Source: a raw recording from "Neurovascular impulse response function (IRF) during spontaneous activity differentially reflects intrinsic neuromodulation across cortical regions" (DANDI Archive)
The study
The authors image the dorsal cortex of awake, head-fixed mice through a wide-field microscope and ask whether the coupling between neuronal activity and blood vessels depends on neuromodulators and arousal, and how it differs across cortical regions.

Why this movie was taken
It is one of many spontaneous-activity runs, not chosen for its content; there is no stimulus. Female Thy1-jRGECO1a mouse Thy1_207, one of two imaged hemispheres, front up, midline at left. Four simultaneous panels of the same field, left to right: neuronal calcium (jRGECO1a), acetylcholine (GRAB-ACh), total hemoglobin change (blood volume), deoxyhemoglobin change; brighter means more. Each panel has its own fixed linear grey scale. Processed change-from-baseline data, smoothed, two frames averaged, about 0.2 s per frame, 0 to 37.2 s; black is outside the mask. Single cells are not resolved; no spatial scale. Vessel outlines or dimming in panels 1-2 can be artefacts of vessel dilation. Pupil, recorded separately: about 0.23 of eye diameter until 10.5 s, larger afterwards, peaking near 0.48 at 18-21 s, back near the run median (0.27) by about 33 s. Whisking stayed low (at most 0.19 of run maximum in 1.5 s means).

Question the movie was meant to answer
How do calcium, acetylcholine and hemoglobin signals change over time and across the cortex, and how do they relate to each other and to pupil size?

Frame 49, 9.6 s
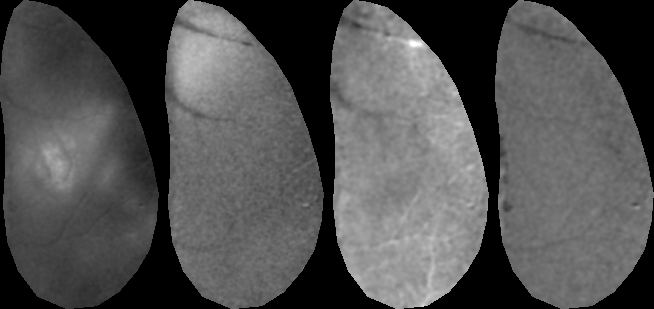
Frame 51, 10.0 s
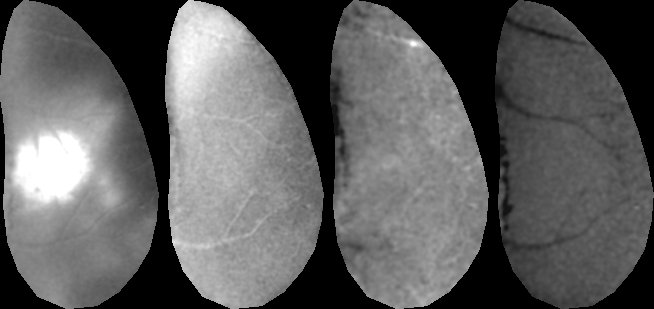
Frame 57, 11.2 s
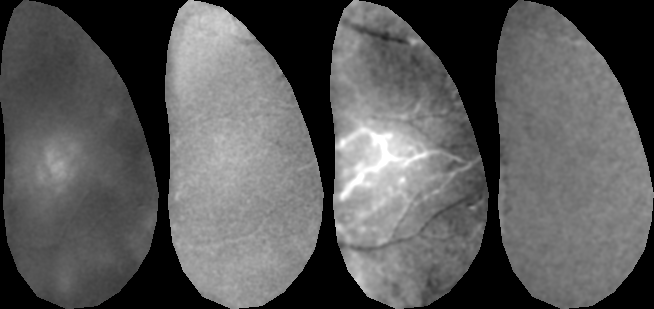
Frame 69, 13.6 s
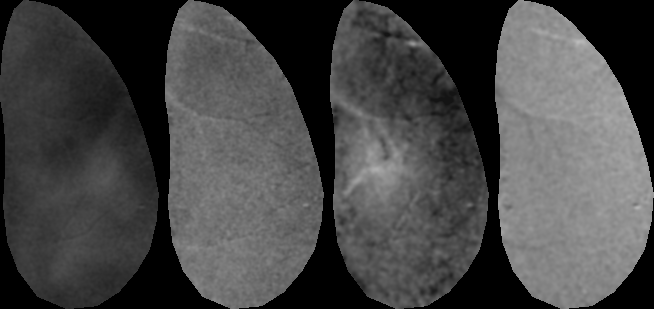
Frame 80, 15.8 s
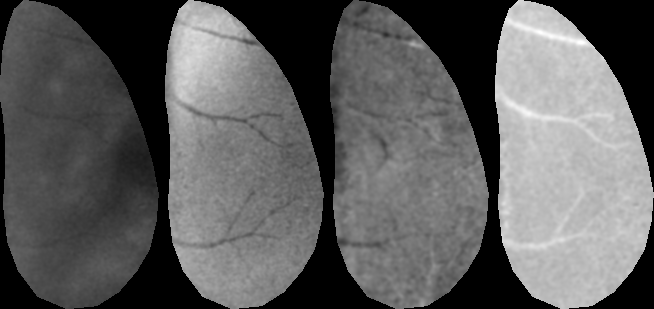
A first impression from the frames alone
The longer second medial burst draws a weaker tissue hyperemia than the first, shorter burst. Seen: medial neurons saturate the calcium display only briefly around 10.0 s, with a rekindling at 10.8 s. Total hemoglobin over them then saturates across a broad tissue patch at 11.6 s. From 17.2 to 18.6 s, and again at 19.8 s, the same neurons saturate the display for longer, yet total hemoglobin at 18.0-20.0 s shows mostly bright arteries over moderately raised tissue. Established: noradrenaline rises with arousal and can constrict cortical vessels. Inference: the same cortex may have a lower vascular gain at peak pupil than at the start of dilation. Alternatives are vessels still recovering from the first dilation, a higher hidden calcium peak at 10.0 s (the first patch looks larger), or a falling hemisphere-wide swing subtracting from the second response. This bears directly on whether coupling depends on state.

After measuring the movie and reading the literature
Long second neural burst, lower blood-volume peak
In one awake mouse, a longer second burst of activity in a medial patch of cortex raised local blood volume to a lower peak than a shorter burst seven seconds earlier, but a change of this size is common across the recordings and its cause could not be determined.

This rests on one pair of bursts in one movie of one mouse. Two tests went against a special explanation, so they come first. When the same early-to-late gain comparison is made for patches across all six movies, 26-63% of fits change as much as this pair, and the median in this movie is itself 0.70. When model settings are learned on other movies, a plain linear kernel (mean R2 0.720) is not beaten by saturation (0.710), pupil (0.706) or history (0.698). Matched bursts over full runs and measured noradrenaline were not available.

What is seen is real. A medial patch of cortex fires strongly at 10 s, as the pupil begins to widen, and again at 16.5-20 s, during its rise to the peak. The first burst is taller (rebuilt local calcium 13.9 vs 10.8%); the second has more integrated calcium (26.9 vs 21.1). Local blood volume nevertheless peaks at 1.86 uM in the second and 2.42 uM in the first, over a smaller area, and display clipping makes this an underestimate. The direction survives the choice of reference region, removal of vessel pixels, drift and possible hemoglobin leak into calcium. The size does not: the gain ratio is 0.59-0.75 by kernel, 0.46 with far blood volume regressed out, 0.77-0.79 by integrals with a shared baseline, and 0.34 with onset baselines. Integrated local blood volume is equal for the two bursts, and the second is not dominated by arteries near the patch.

The cause is untested. Pupil, burst duration and leftover dilation (about 0.6 uM) differ together. In the main movie the pupil model predicts the first half well from the second (RMSE 0.36) but the second half worst from the first (0.79, linear 0.55). Lower gain at larger pupil appears in 1 of 3 comparable movies; one shows the reverse, and in the same mouse's other run gain halves at equal pupil while a small burst at small pupil is also weak. History dependence wins in that run only. I therefore read it as ordinary variation of local gain, with sublinear or noradrenergic effects possible.

The record already says that the calcium kernel fails at high arousal; the paper was not found. The nearest opened paper, PMC4922613, ties global blood volume to pupil. What remains new is one example. Processing is unlikely to have made the lower peak, but selection of a striking pair from a high-pupil-variance excerpt could make it look special. The decisive test is matched medial bursts over full runs, compared by pupil and by noradrenaline.

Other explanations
1) Arousal-linked constriction lowers gain at large pupil (about 20%). For: pupil 0.44 vs 0.31; in-sample R2 0.897 vs linear 0.865, and rec_16123991 0.801 vs 0.731; trained on the late half of the main movie, pupil predicts the early half best (RMSE 0.36 vs 0.44 linear). Against: trained on the early half it predicts the late half worst (0.79 vs 0.55 linear); it beats linear in-sample in 2 of 5 movies; rec_16123993 goes the other way; noradrenaline was not measured. 2) History-dependent or sublinear coupling (about 25%, overlapping the best reading). For: history clearly wins in rec_16123982 both ways (RMSE 0.23, 0.24 vs linear 0.57, 0.47); saturation beats linear in-sample in 3 of 5 movies. Against: history wins only one way in the main movie (0.50 but 0.74 the other way), and not across movies. 3) Higher hidden calcium peak in episode 1: true but insufficient. 4) Hemisphere-wide swing: does not remove the difference; ratio 0.59-0.75 over references, 0.46 with far HbT as regressor. 5) Hemoglobin leak into calcium: fine-scale coefficient 0.45% per uM, r 0.25; corrected or assumed leaks give 0.62-0.74. 6) Calcium not proportional to spiking: untested. 7) Vessel-edge motion: vessel pixels excluded, ratio barely changes.

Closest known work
Nearest opened source: the dataset record, same preparation and general claim; left as new is only one paired-burst example, with no demonstrated cause. Nearest opened paper: PMC4922613, global hemodynamics follow pupil in awake mouse visual cortex and noradrenaline is suggested; the opened passages do not report a local gain change. PMC9010417 (opened): locomotion alters evoked hemodynamics, mostly not after subtracting spontaneous trials; evoked. PMC10352318 (opened): awakening masks evoked blood volume in neonates; sleep-wake. PMC10923894 (opened): removing noradrenergic fibres attenuates some and potentiates other evoked arteriole responses. PMC12516802 (opened): review; noradrenaline makes hyperemia localised and short-lived. PMC10592480 (opened): red-shifted calcium indicators with HbT and pupil; consistent with linear convolution. PMC9780254 (abstract only): sustained activation recruits a late dilation, opposite in direction.

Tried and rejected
Revised after checking. My first report put sublinear coupling at about 60% and the arousal reading at 0.2-0.3; held-out and null tests do not support that confidence. I had also left out the third burst in rec_16123982, which fits neither size nor pupil. Rejected: hidden calcium or clipping as sole cause; reference choice, vessel pixels, drift and hemoglobin leak as sole cause. Power-law (R2 0.862) and undershoot (0.858) models do not beat linear (0.865) in the main movie; nonlinear and pupil models are no better than linear in rec_16123966 and rec_16123993. My first grey offset (25) in a check was wrong; later calls use 20. Could processing have produced it? Clipping of the 8-bit display hides part of both signals: HbT clipping works against the finding, and calcium reconstruction depends on one spatial template (the two burst templates correlate at only 0.84). Two-frame averaging and 1-1.5 px smoothing cannot create a multi-second difference. The excerpt matters: it is 37 s of a long run, drawn from the half where pupil varies most, and this pair was picked by eye. Wide-field averaging over depth and the authors' earlier baseline and hemoglobin correction could not be checked.

